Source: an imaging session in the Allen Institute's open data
# A visual cortex that rings: rhythm, running and depth in one column of mouse V1

When a strong, slowly drifting pattern vanished from the screen, the primary visual cortex (V1) of this mouse did not simply settle. Its activity collapsed, rebounded 0.3 seconds after the pattern had gone, collapsed again and often rebounded once more. It rang about four times a second, and it did so while the mouse was running hard. When the mouse rested, the arrival of a pattern set off ringing too.

The ringing went with a rearrangement of activity across the cortex. On ringing trials at rest, cells near the surface fired more than they did during running, and deeper cells fired less. The familiar rule that running boosts visual responses held at depth. Near the surface, it held only when the resting cortex was not ringing.

## The circuit and the experiment

V1 receives signals from the eye by way of the thalamus, mainly in layer 4. Layer 4 drives layers 2 and 3, which send the result to other cortical areas. Above them lies layer 1, whose few neurons are inhibitory. Inhibition, feedback and arousal signals all shape what passes upward.

The mouse was a five-month-old male whose neurons, excitatory and inhibitory alike, made the fast calcium indicator jGCaMP8s, tethered to ribosomes to concentrate it in cell bodies. A two-photon microscope followed 2,748 cells for an hour in a column 400 µm wide, at eight depths from 41 to 322 µm. That probably spans layer 1 to layer 4. Each cell was sampled 10.7 times a second, and because pairs of depths were visited in turn, the column as a whole was sampled four times faster. Activity is given as the percentage rise in fluorescence over baseline (ΔF/F), or as firing inferred from it.

The mouse had no task. It watched striped gratings drift in eight directions, each for two seconds with one second of grey between. Two blocks varied contrast from 5% to 80% at a drift rate of 1 Hz, meaning one stripe cycle per second. Two others varied drift rate from 1 to 15 Hz at 80% contrast. A few of the 1,120 trials were blank. The logged stimulus times were one second late, as both the cells and the display's timing signal showed, and all times here allow for this.

Ordinary tuning was strong: 69% of cells had direction preferences that repeated well between the two halves of the hour. The behaviour was more striking. The mouse covered about 875 m in long bouts at around 44 cm/s, and otherwise stood almost still. It stopped partway through each drift-rate block, so the cortex met the same stimuli in both states, twice over.

## 1. At rest, a grating sets the column ringing

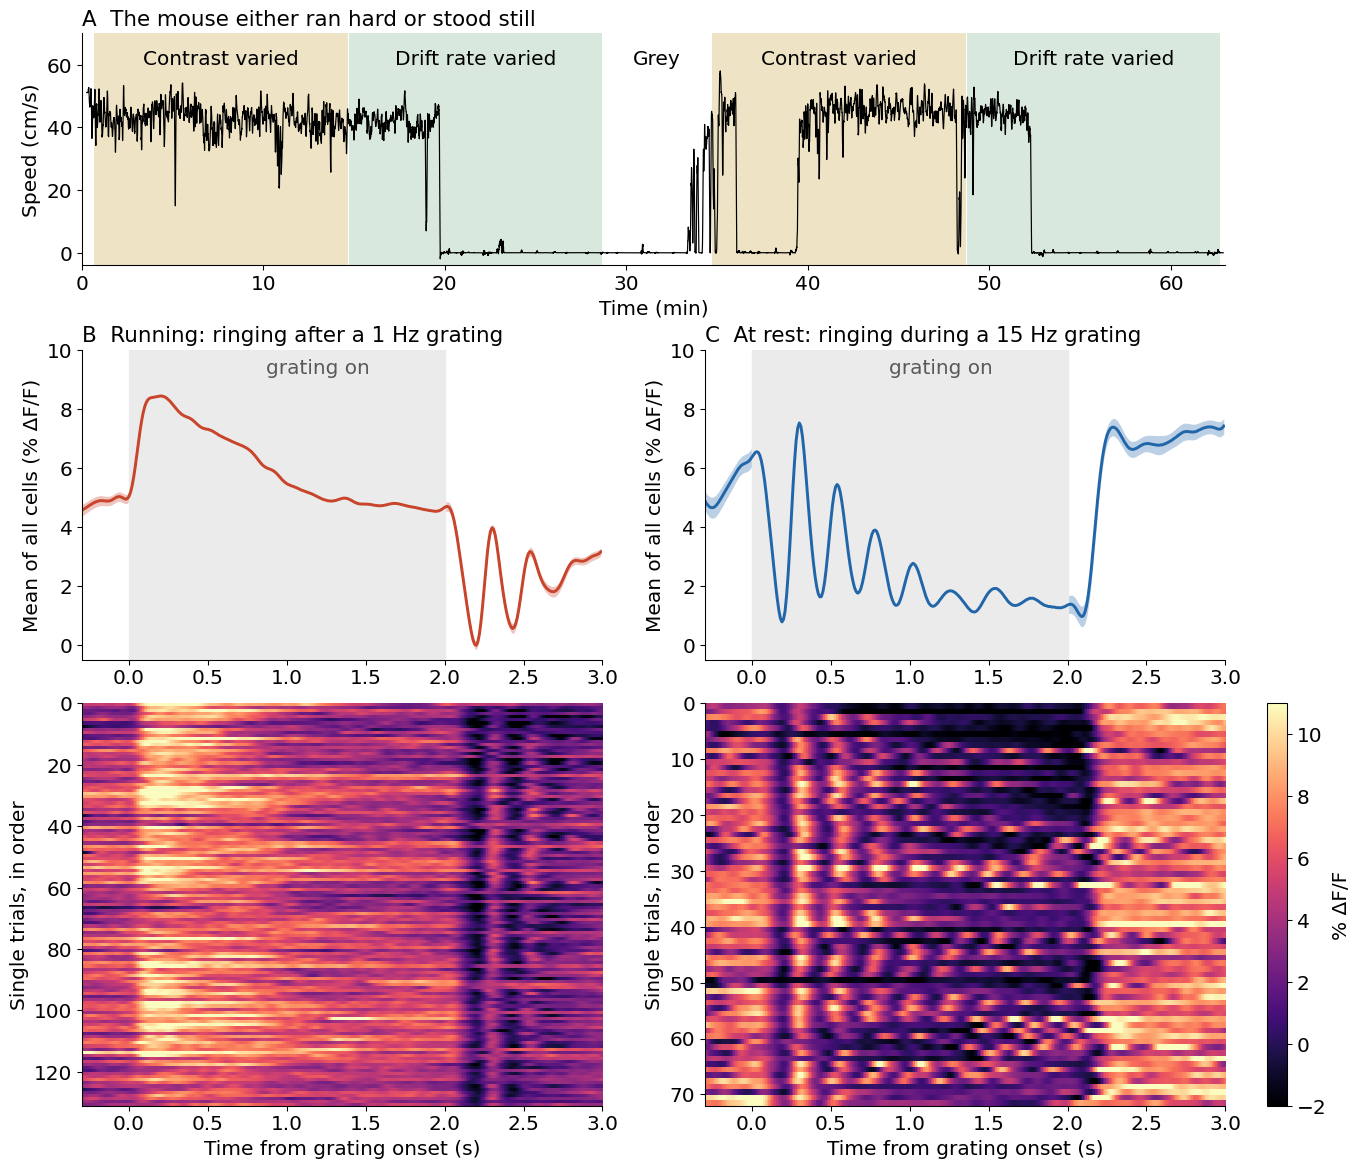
In the resting mouse, a strong grating drove the population's activity down within about 0.2 seconds. A train of peaks followed. For the 15 Hz grating in panel C, they came at 0.30, 0.54, 0.78 and 1.02 seconds, regularly enough to line up across single trials.

A trial counts here as ringing if its 3–7 Hz fluctuation exceeded that seen in the middle of 99% of running trials. In the drift-rate blocks, onset ringing occurred on 258 of 349 resting trials (74%) and on 1 of 168 running trials. It first appeared five to six seconds after each stop. Rest alone was not enough. During minutes of rest before a grey screen, only 14% of comparable stretches crossed the threshold.

The rhythm involved every depth, and the upper and lower halves of the column rose and fell together (correlation 0.90). Sixty percent of cells rose reliably at the first peak of the 15 Hz response. About 30% still did after all the glow from surrounding tissue was subtracted. Almost none moved the opposite way, as many should if the brain were merely shifting under the microscope.

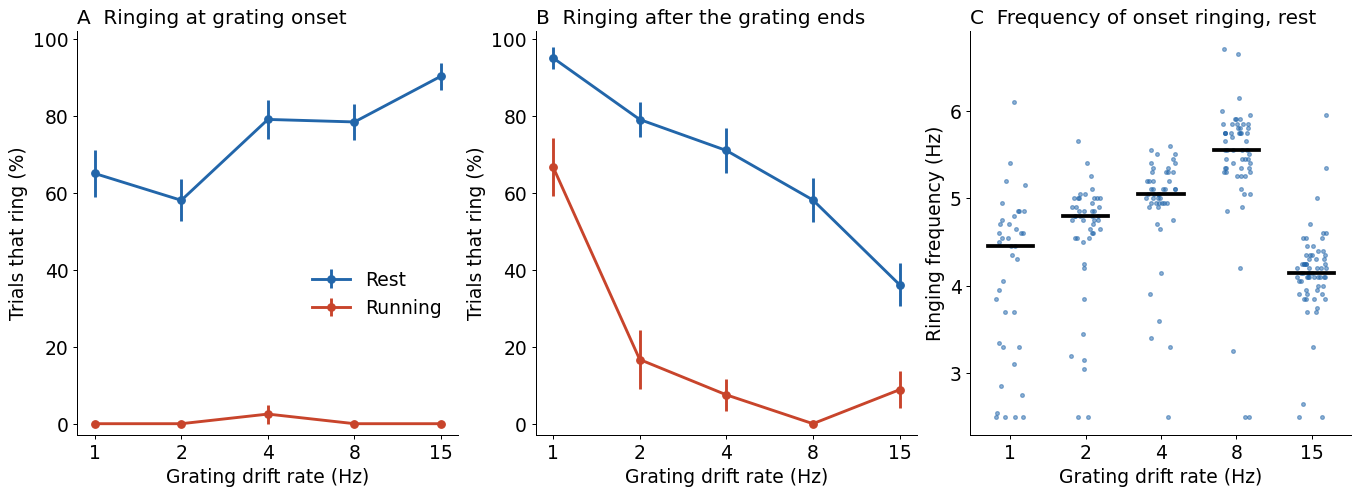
The cortex was not copying the stimulus. As panel C shows, drift rates of 1, 2, 4 and 8 Hz produced ringing at about 4.5, 4.8, 5.1 and 5.6 Hz, and 15 Hz drift brought it back down to 4.2 Hz. A fifteenfold range of input moved the rhythm by only a third. This suggests a circuit with its own preferred period, which the input can nudge.

Electrical recordings have described a similar 3–5 Hz rhythm in mouse V1 (Einstein and colleagues, 2017) and tied it to the loop between thalamus and cortex (Nestvogel and McCormick, 2022). A likely mechanism is that thalamic cells, once inhibited, rebound in a burst that excites cortex and recruits the next round of inhibition. The thalamus was not recorded here. Familiar stimuli also promote 5 Hz oscillations (Gao and colleagues, 2021), but this session cannot show whether experience contributed.

Einstein and colleagues found that the rhythm reduces visual responsiveness. Here the coarse message survived, at least when summed over a grating. The population still identified the direction on 98% of ringing trials, using a readout learned only from running trials. Stronger ringing did go with weaker tuned responses in deep cells, but with stronger ones near the surface.

## 2. The end of a slow grating makes even the running cortex ring

Running all but abolished ringing at onset, yet the circuit could still oscillate. When a 1 Hz grating of 80% contrast ended, the column rang on 93 of 131 running trials (71%), with the mouse moving at 46 cm/s on average. Activity hit a trough 0.20 seconds after the grating vanished and peaked at 0.30 and 0.54 seconds. The second peak was clear on about half of all these trials, and 46% of cells took part reliably in the first.

The trigger was specific. During running, ringing followed at most 2% of gratings with contrasts up to 20%, 29% of those at 40%, and 73% of those at 80%. Drift rate mattered as much (panel B above). Ringing followed 67% of 1 Hz gratings, 17% of 2 Hz gratings and about 10% or fewer of faster ones. The mouse ran at similar speeds throughout, so footfall is a poor explanation. At rest the same slow grating left ringing behind on 95% of trials.

Other work has also seen this rhythm after gratings end (Haziza and colleagues, 2025), and further studies have seen it in moving mice. What this session adds is that running gated the two triggers very differently. One guess is that a strong, slow grating builds up inhibition that briefly outlasts its excitation. Removing the grating would then push the loop low enough to rebound, despite arousal. The fastest gratings had already lowered cortical activity, which may leave less excitation to withdraw, though this cannot explain the drop at 2 Hz. The first two peaks had the same timing after a slow grating ended as after a 15 Hz grating began, which hints at one oscillator with two ways in.

## 3. Ringing goes with a shift of activity toward the surface

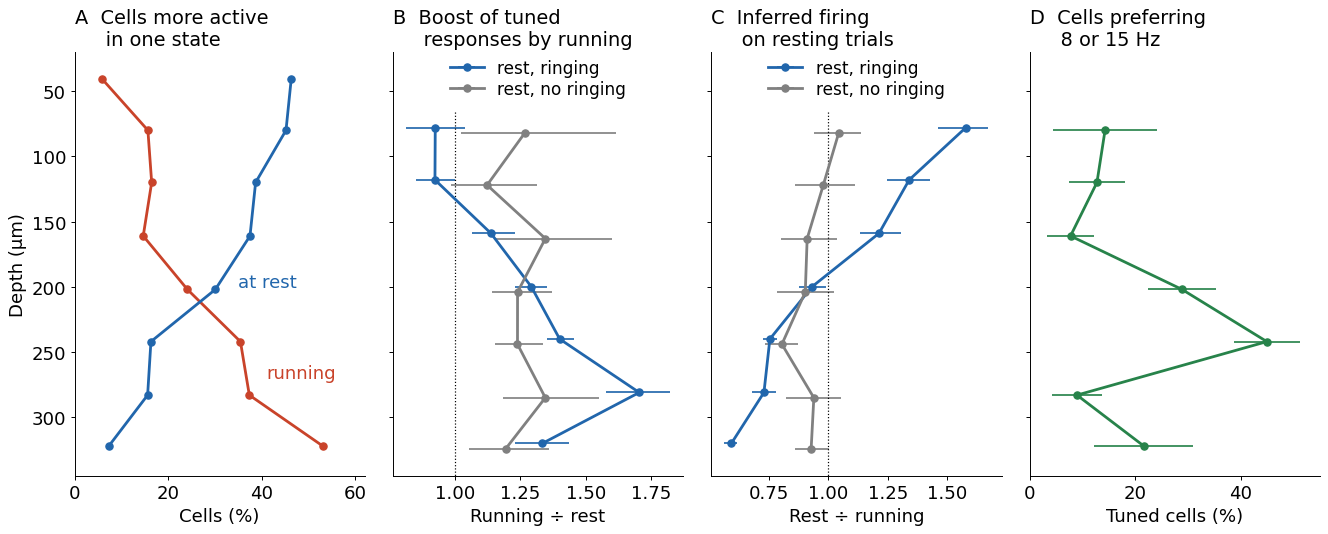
Running is known to strengthen visual responses in mouse V1 (Niell and Stryker, 2010). Here, during strong gratings, 27% of cells were more active when the mouse ran and as many were more active when it rested. Each of these cells showed its preference in both drift-rate blocks, half an hour apart. Fewer than 1% of cells switched sides.

Depth sorted the two groups (panel A). At 80–161 µm, 39% of cells favoured rest and 16% favoured running. At 242–322 µm the proportions were reversed, at 14% and 41%. The crossover lay near 200 µm.

Tuned responses, meaning a cell's response to its best direction minus that to the perpendicular directions, followed a similar gradient. Overall, running left them unchanged at 80–120 µm and multiplied them by 1.43 at 242–283 µm (95% interval 1.37–1.49). But the gradient depended on the rhythm (panel B). Judged over the whole grating, all but 57 resting trials rang. Relative to the ringing trials, running multiplied superficial responses by 0.93 and deep ones by 1.47. Relative to the other 57, the two factors were much alike, at 1.16 and 1.27. The surface also kept its boost relative to a three-minute rest in the second contrast block, when onset ringing was uncommon: there the factors were 1.46 near the surface and 1.24 at depth.

Overall firing behaved similarly (panel C). On resting trials that rang, superficial cells fired 33% more than during running, and deep cells fired 29% less. Without ringing, they fired 4% and 11% less, although in fluorescence most of the deep deficit remained. The tilt toward the surface appeared at every drift rate, but in different ways. With slow gratings, ringing mainly went with less firing at depth. With 8 and 15 Hz gratings it went with more firing throughout, above all near the surface. Neurons whose activity grew with ringing in one block also tended to favour rest in the other.

Superficial cells that seem to be suppressed by running may therefore be cells that the resting rhythm recruits. Synchronous volleys might push these otherwise quiet cells over threshold, while the pauses between volleys cost steadily firing deep cells their spikes. This is a guess. Ringing was weaker when the mouse fidgeted, so a third factor such as low arousal could cause both effects.

Superficial cells favouring rest were also somewhat commoner in dim parts of the tissue than in bright parts (47% against 35%), so changing blood-vessel shadows may inflate their number. Shadows would not readily explain the dependence on ringing, or a 43% change in tuned responses.

## 4. Cells that prefer fast motion gather in a thin band

Most of this column preferred slow drift. Of about 1,000 cells with strong, repeatable tuning, 43% responded best at 1 Hz, the slowest rate shown. Fast gratings quietened the population: during running, mean activity fell from 5.2% ΔF/F at 1 Hz to 1.5% at 15 Hz.

One depth stood out (panel D). At 242 µm, 45% of tuned cells preferred 8 or 15 Hz. The share was 29% at 202 µm and only 8% at 161 µm. Just below the band, at 283 µm, it dropped to 9%, and it recovered partly to 22% at the deepest level. The peak appeared in both blocks (43% and 47%) and in both running and rest (45% and 47%). Within the band, fast and slow cells were intermingled, with no detectable clustering.

The band probably lies near the border of layers 3 and 4. Its cells might receive a distinct, fast stream of thalamic input, or escape inhibition that fast gratings impose on their neighbours. Neither the layer border nor the inputs were measured, and the deepest cells gave noisier signals.

## 5. Contrast changes which cells respond

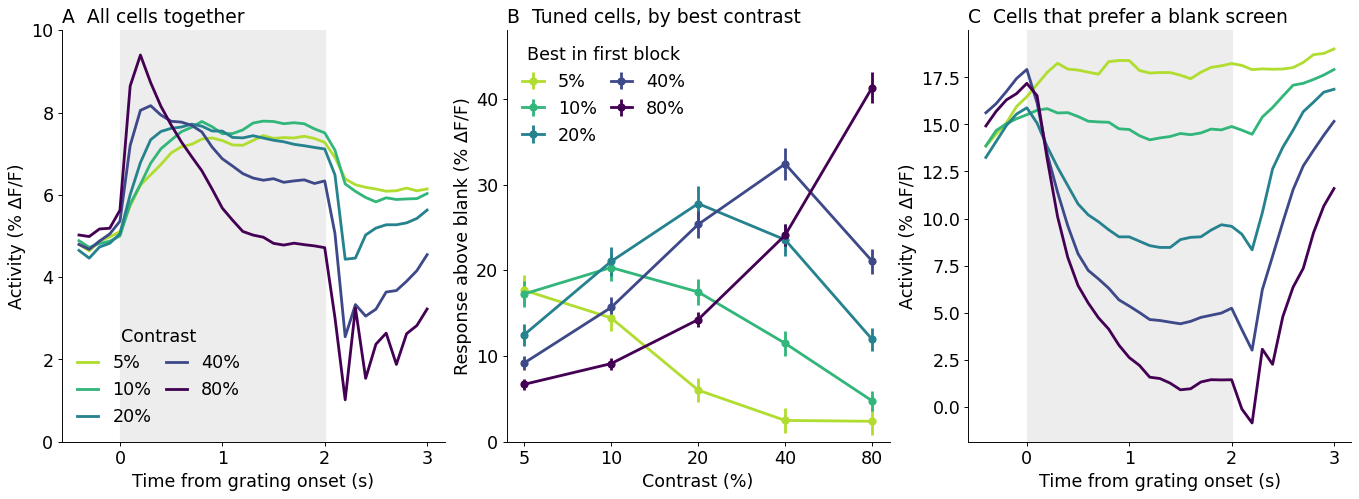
In the running mouse, stronger gratings produced more total activity only briefly (panel A). In the first 0.4 seconds, mean activity rose with contrast, from 6.3% ΔF/F at the faintest to 8.7% at the strongest. During the grating's last second the order was nearly reversed. A 10% grating sustained 7.7% ΔF/F, and an 80% grating only 5.0%. Raw fluorescence and inferred firing also placed the strongest grating below the faint ones.

Individual cells divided up the contrast range. Of 1,509 cells tuned for direction in the first contrast block, only 32% responded best at 80% contrast, and 27% responded best at 5% or 10%. Panel B shows the same cells in the second block, where each group peaked at the same contrast again.

The cells that preferred faint gratings rose 18% ΔF/F above their blank level at 10% contrast, but only 4% at 80%. They were properly selective, giving almost nothing to a faint grating moving at right angles to their best direction. Faint patterns were well represented as a result. At 5% contrast, the population identified the direction on 97% of held-out trials, where chance is one in eight.

Millman and colleagues (2020) described layer 2/3 cells that prefer low contrast, along with a candidate mechanism. Inhibitory VIP cells are active at low contrast and restrain a second inhibitory class, the somatostatin cells, which take over at high contrast. Delayed inhibition of that kind would fit the early rise and later reversal seen here. Low-contrast cells showed no decline between 120 and 322 µm in this column. That study found them less common with depth, but scarce only in layers 5 and 6, below the reach of this recording.

## 6. One cell in eight prefers a blank screen to a strong grating

For 347 cells (13%), strong gratings in every direction gave less activity than no grating at all. These cells were tonically active on grey and reported high contrast by falling silent. Panel C above shows cells picked out this way in the first block and measured in the second. Their activity was about 18% ΔF/F on blank trials, 10% at 20% contrast and 3% at 80%. The fall was half complete in under 0.4 seconds, and recovery was still under way when the next grating arrived. About 30% of them were nonetheless excited by a faint grating in their best direction, so they overlap with the low-contrast cells.

The group was commonest in layer 1, where it made up 21 of 67 cells (31%), against 12% elsewhere. Running on a grey screen roughly doubled its activity, although that estimate rests on only 35 seconds of running.

These cells account for much of the population's paradoxical response to contrast. Without them, mean activity over the whole grating rose up to 40% contrast and dipped only slightly at 80%. VIP cells are known to be excited by running and suppressed by strong gratings, so some of the group may be VIP or layer 1 interneurons. The group seems too large for those sparse classes alone, and probably includes excitatory cells held down by broadly tuned inhibition.

## 7. Responses hold for an hour, but recover slowly from a run

At 80% contrast, the best-driven cells reached half their response in about 0.1 seconds, and their fluorescence lost at most 10% between the first stripe cycle and the second. At 5% contrast they took about 0.3 seconds, and then gained 21%. Calcium accumulates, however, and inferred firing fell by 25–30% between cycles at both contrasts, so the steady glow probably hides some adaptation.

The previous grating left no consistent trace. In the contrast blocks, inferred firing in the first half-second was 11–14% lower after a strong grating of the same orientation, but fluorescence, starting from leftover calcium, reached the same level. In the drift-rate blocks, repetition instead raised firing by a few percent. Brief synaptic depression cannot be told apart from the indicator's own memory here.

Over the hour, tuned responses during running changed by only a few percent. Stopping mattered much more. Within 30 seconds of each long run ending, tuned responses dropped to about 65% of their running size. They then crept back while the mouse stayed still, reaching 86% in the first rest and 74% in the second after six to nine minutes. Bleaching would predict a continued decline. A slow readjustment of excitability after arousal signals are withdrawn is one possibility, and a changing pupil is another. Either way, the measured benefit of running depended on how long the mouse had been resting.

## How far this reaches

These measurements come from one column in one mouse, with two long stops, and rest came after running in both drift-rate blocks. Cell types were not identified, and no pupil or eye measurements were available, so running cannot be separated from arousal. Within those limits, the column kept a stable code for direction while its state changed considerably: a readout learned in the first half hour named the direction on more than 99% of trials in the second. State predicted whether the column rang and how activity was shared between depths. Recording thalamus and cortex together, and interrupting the rhythm, would test whether ringing itself shifts activity toward the surface.

